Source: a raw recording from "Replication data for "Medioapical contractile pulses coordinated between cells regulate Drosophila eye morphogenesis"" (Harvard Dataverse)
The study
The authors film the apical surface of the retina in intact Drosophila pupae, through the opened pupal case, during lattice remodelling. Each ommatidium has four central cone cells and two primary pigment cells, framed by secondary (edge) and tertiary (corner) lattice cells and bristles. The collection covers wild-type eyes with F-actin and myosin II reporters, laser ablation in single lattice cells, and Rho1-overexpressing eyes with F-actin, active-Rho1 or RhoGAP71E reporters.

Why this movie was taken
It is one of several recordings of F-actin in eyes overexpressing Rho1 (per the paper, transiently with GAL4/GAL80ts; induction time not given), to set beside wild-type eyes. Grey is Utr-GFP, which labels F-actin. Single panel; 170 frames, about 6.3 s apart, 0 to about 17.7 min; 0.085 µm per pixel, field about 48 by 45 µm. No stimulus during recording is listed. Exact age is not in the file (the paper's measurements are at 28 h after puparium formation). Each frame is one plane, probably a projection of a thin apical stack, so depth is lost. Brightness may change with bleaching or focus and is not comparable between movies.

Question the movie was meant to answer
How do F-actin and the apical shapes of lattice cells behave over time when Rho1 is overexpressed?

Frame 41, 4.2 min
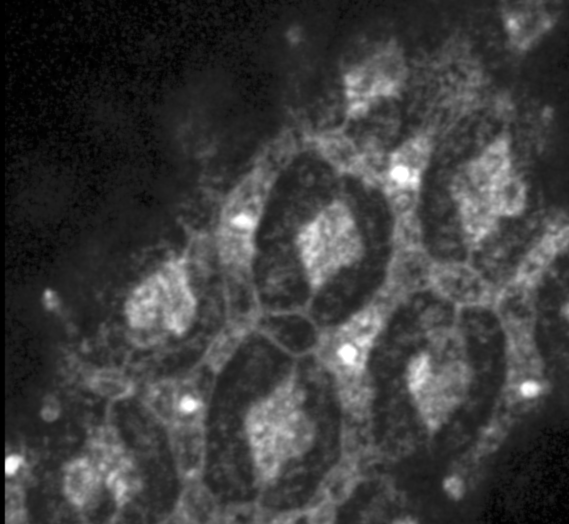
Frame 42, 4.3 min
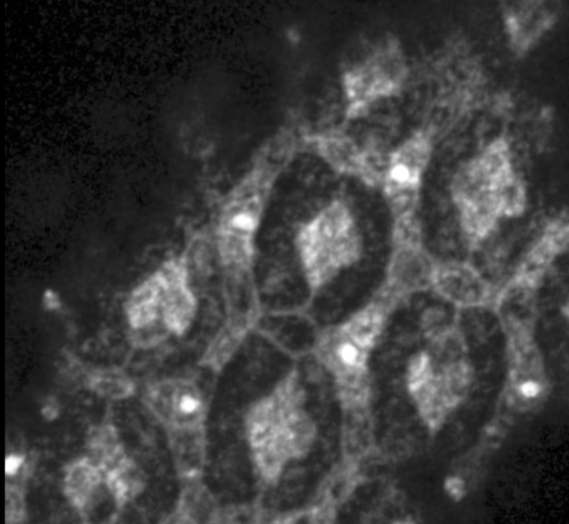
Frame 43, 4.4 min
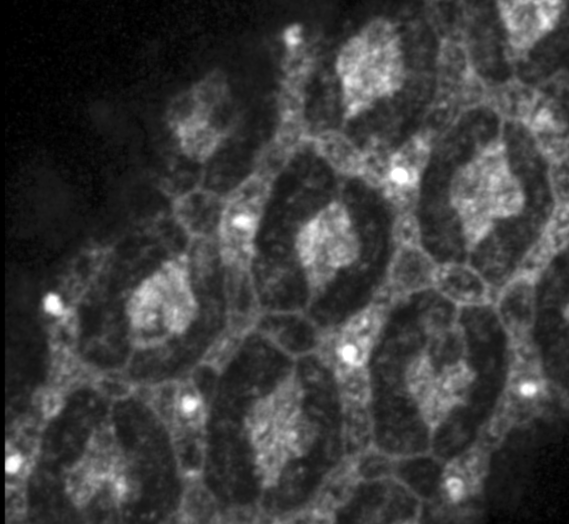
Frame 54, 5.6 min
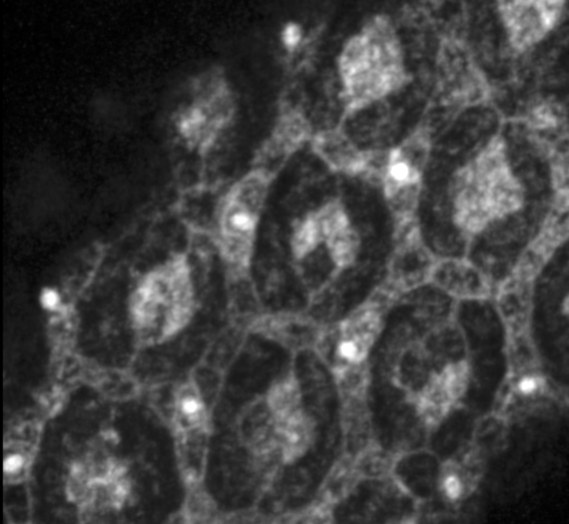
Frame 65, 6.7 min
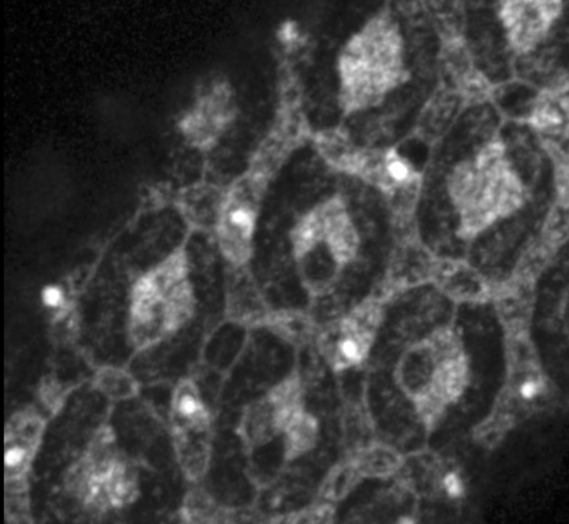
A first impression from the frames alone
Cone cells of one ommatidium may clear medial F-actin in relay, each starting as a partner recovers. The frames and notes suggest handovers, not just independent single-cell losses. In the lower interior neighbour the upper cone cell clears first (from about 3.6 min). The marginward cell then empties and recovers by about 7.6 min, the lower cell clears as that happens and refills by about 11.1 min, and the marginward cell clears again from about 11.3 min. In the central ommatidium the upper cell thins near 7.8 min, just as the lower cell refills. In the ommatidium below, the lower cell clears as its marginward partner partly recovers. Inference: the four cells may compete for a limited actin or Rho1-effector pool, or an emptied soft cell may carry the strain that keeps its partners assembled. Brief overlaps (two sparse cells near 5-6.5 min) and the joint loss at 15-16 min show the exclusion is not strict, and chance could produce a few handovers.

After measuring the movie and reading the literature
Cone cells empty singly; no relay detected
In two fly eyes making extra Rho1, single lens-forming cone cells empty and refill their apical actin mesh, but only 4 of 24 emptyings began within a minute of a neighbour's recovery, about the 5 expected by chance, and 3 of those 4 were in one ommatidium.

First, what limits this report: a relay in only some ommatidia cannot be excluded, because my positive control was a perfect relay. Cell area, wild-type partner timing and single-cell ablation were not tested, and the source paper could not be read.

The events are real. In both Rho1 eyes single cone cells lose their medial actin mesh, keep a bright rim and refill over minutes while touching cells stay bright. Focus loss does not easily explain that, although in a thin projection a mesh displaced in depth would also look dark. Deep holes occur in 6 of 9 Rho1 ommatidia and about 2 of 22 wild-type ones, one confirmed by eye. Whether Rho1 causes the difference is untested. Pulsatile medial myosin in cone cells is already published.

The reported order is partly right. In the lower interior ommatidium two handovers fit within 0.3 min, but the step before is an overlap. In the ommatidium below, the bottom cell falls 3.5 min before the left one half-recovers; in the central one, the top cell falls 1.6 min before the bottom one does.

The reader's refutation test came out against a general relay. Of 24 complete clearings in eight ommatidia of two eyes, 4 began within a minute of a partner's recovery; shifted traces give 4.9 (p=0.77). Three of those 4 are in the lower interior ommatidium; none of the 4 clearings in the other two named ommatidia qualifies. Other thresholds and disc placements agree. An imposed relay is detected, 14 of 24.

Competition is not supported either. Over eight ommatidia partners correlate at +0.16 (null -0.09 to 0.12), and cluster totals vary more than shifted traces allow (1.43 against 0.73-1.30). But this positive coupling is not significant in Eye 1 alone or in the named three, one ommatidium with shallow dips has the largest ratio, and another turns compensatory (0.55) after correction. Top and bottom cells oppose each other in two named ommatidia and agree in the third. Onsets cluster within 1.5 min of a partner's onset (15 of 24, null 7.1, p=0.008), but post hoc, not at 1 min (p=0.19), and 0 of 24 at 0.5 min. I claim no coupling of either sign.

Processing: smoothing over about 13-15 s cannot create delays of minutes. The 18-21 min excerpts hold about one clearing per cell, and clearings cut by the ends are excluded. Discs were placed by hand, unblinded.

Best reading: irregular single-cell cycles with chance handovers. The mechanism is untested.

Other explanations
1. Limited shared actin or Rho1-effector pool. For: T-B antagonism in 'R' and 'L'; ratio 0.55 in A after correction. Against: T-B +0.56 in 'C'; overall ratio 1.43; partners dim on average. About 5%.
2. Strain transfer from an emptied soft cell. For: emptied cells look swollen; L and T rise as B clears in 'R'. Against: overlaps are not rarer than chance (fraction of co-cleared frames 0.38, null 0.30). Only a strong form is opposed; area and strain were not measured. About 7%.
3. Short-lag spread or a common influence, partners clearing within 1.5 min. For: 15/24 vs 7.1, p=0.008. Against: post hoc, p=0.19 at 1 min, 0/24 at 0.5 min, and mean correlation not significant in Eye 1 or the named three. About 15%; compatible with the main explanation.
4. Focus, projection or drift. For: focus jump at frames 42-43, fading field edges; a mesh moving out of the stack would also look dark. Against: one cell dark with a sharp rim beside bright neighbours, no duplicate frames, repeats in another eye. About 5% for deep clearings; more for shallow shared dips as in U.

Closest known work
Nearest: PMC8180261 (passages opened), live imaging of pulsatile apical-medial MyoII meshworks in fly retinal cone cells. Same: cell type, medial pulsing. Differs: myosin, no Rho1 overexpression, no timing between cone cells in the passages read. Left as new: the F-actin clearing times in single cone cells under Rho1 and the negative relay test; modest.

PMC4445457 (passages opened): in gastrulation, ratcheted pulses have more neighbouring pulses than randomised data. Same: neighbour timing tested against randomisation. Differs: tissue, reporter.

PMC4656187 (opened): amnioserosa neighbours in or out of phase; neighbour effect on whole-cell area nearly indistinguishable from random pairs. Differs: tissue, myosin and area.

PMC5443664 (keyword passages only): cone-cell contractility; no pulsing passage found.

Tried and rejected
- First detector merged two clearings of one cell; replaced by trough prominence; a left-bound error there fixed in a check. Handovers against null: 11/25 (p=0.63), 3/24 (p=0.89), 4/24 (p=0.77).
- Some a check figures (co-onset at 0.5 min, per-eye handovers) predate that fix, which moved one event.
- Focus: removing signal shared with other ommatidia left the mean unchanged.
- Between-ommatidium comparison: within-cluster r 0.18 vs -0.08 here, 0.13 vs 0.06 in Eye 1; strongly negative pairs no commoner within clusters.
- Automatic hole screen is noisy: a wild-type cluster scoring 0.24 shows only faint thinning.
- Ommatidium T excluded (loses focus early). Clearings cut by the start or end of the movie, including the joint loss in 'C', are excluded from the 24; the exclusion does not favour the no-relay result.
- Not run, tool calls spent: cell segmentation and area, wild-type partner timing, 'R' tested alone, power for a partial relay. Needs new experiments: ablation or photo-inhibition of one cone cell.

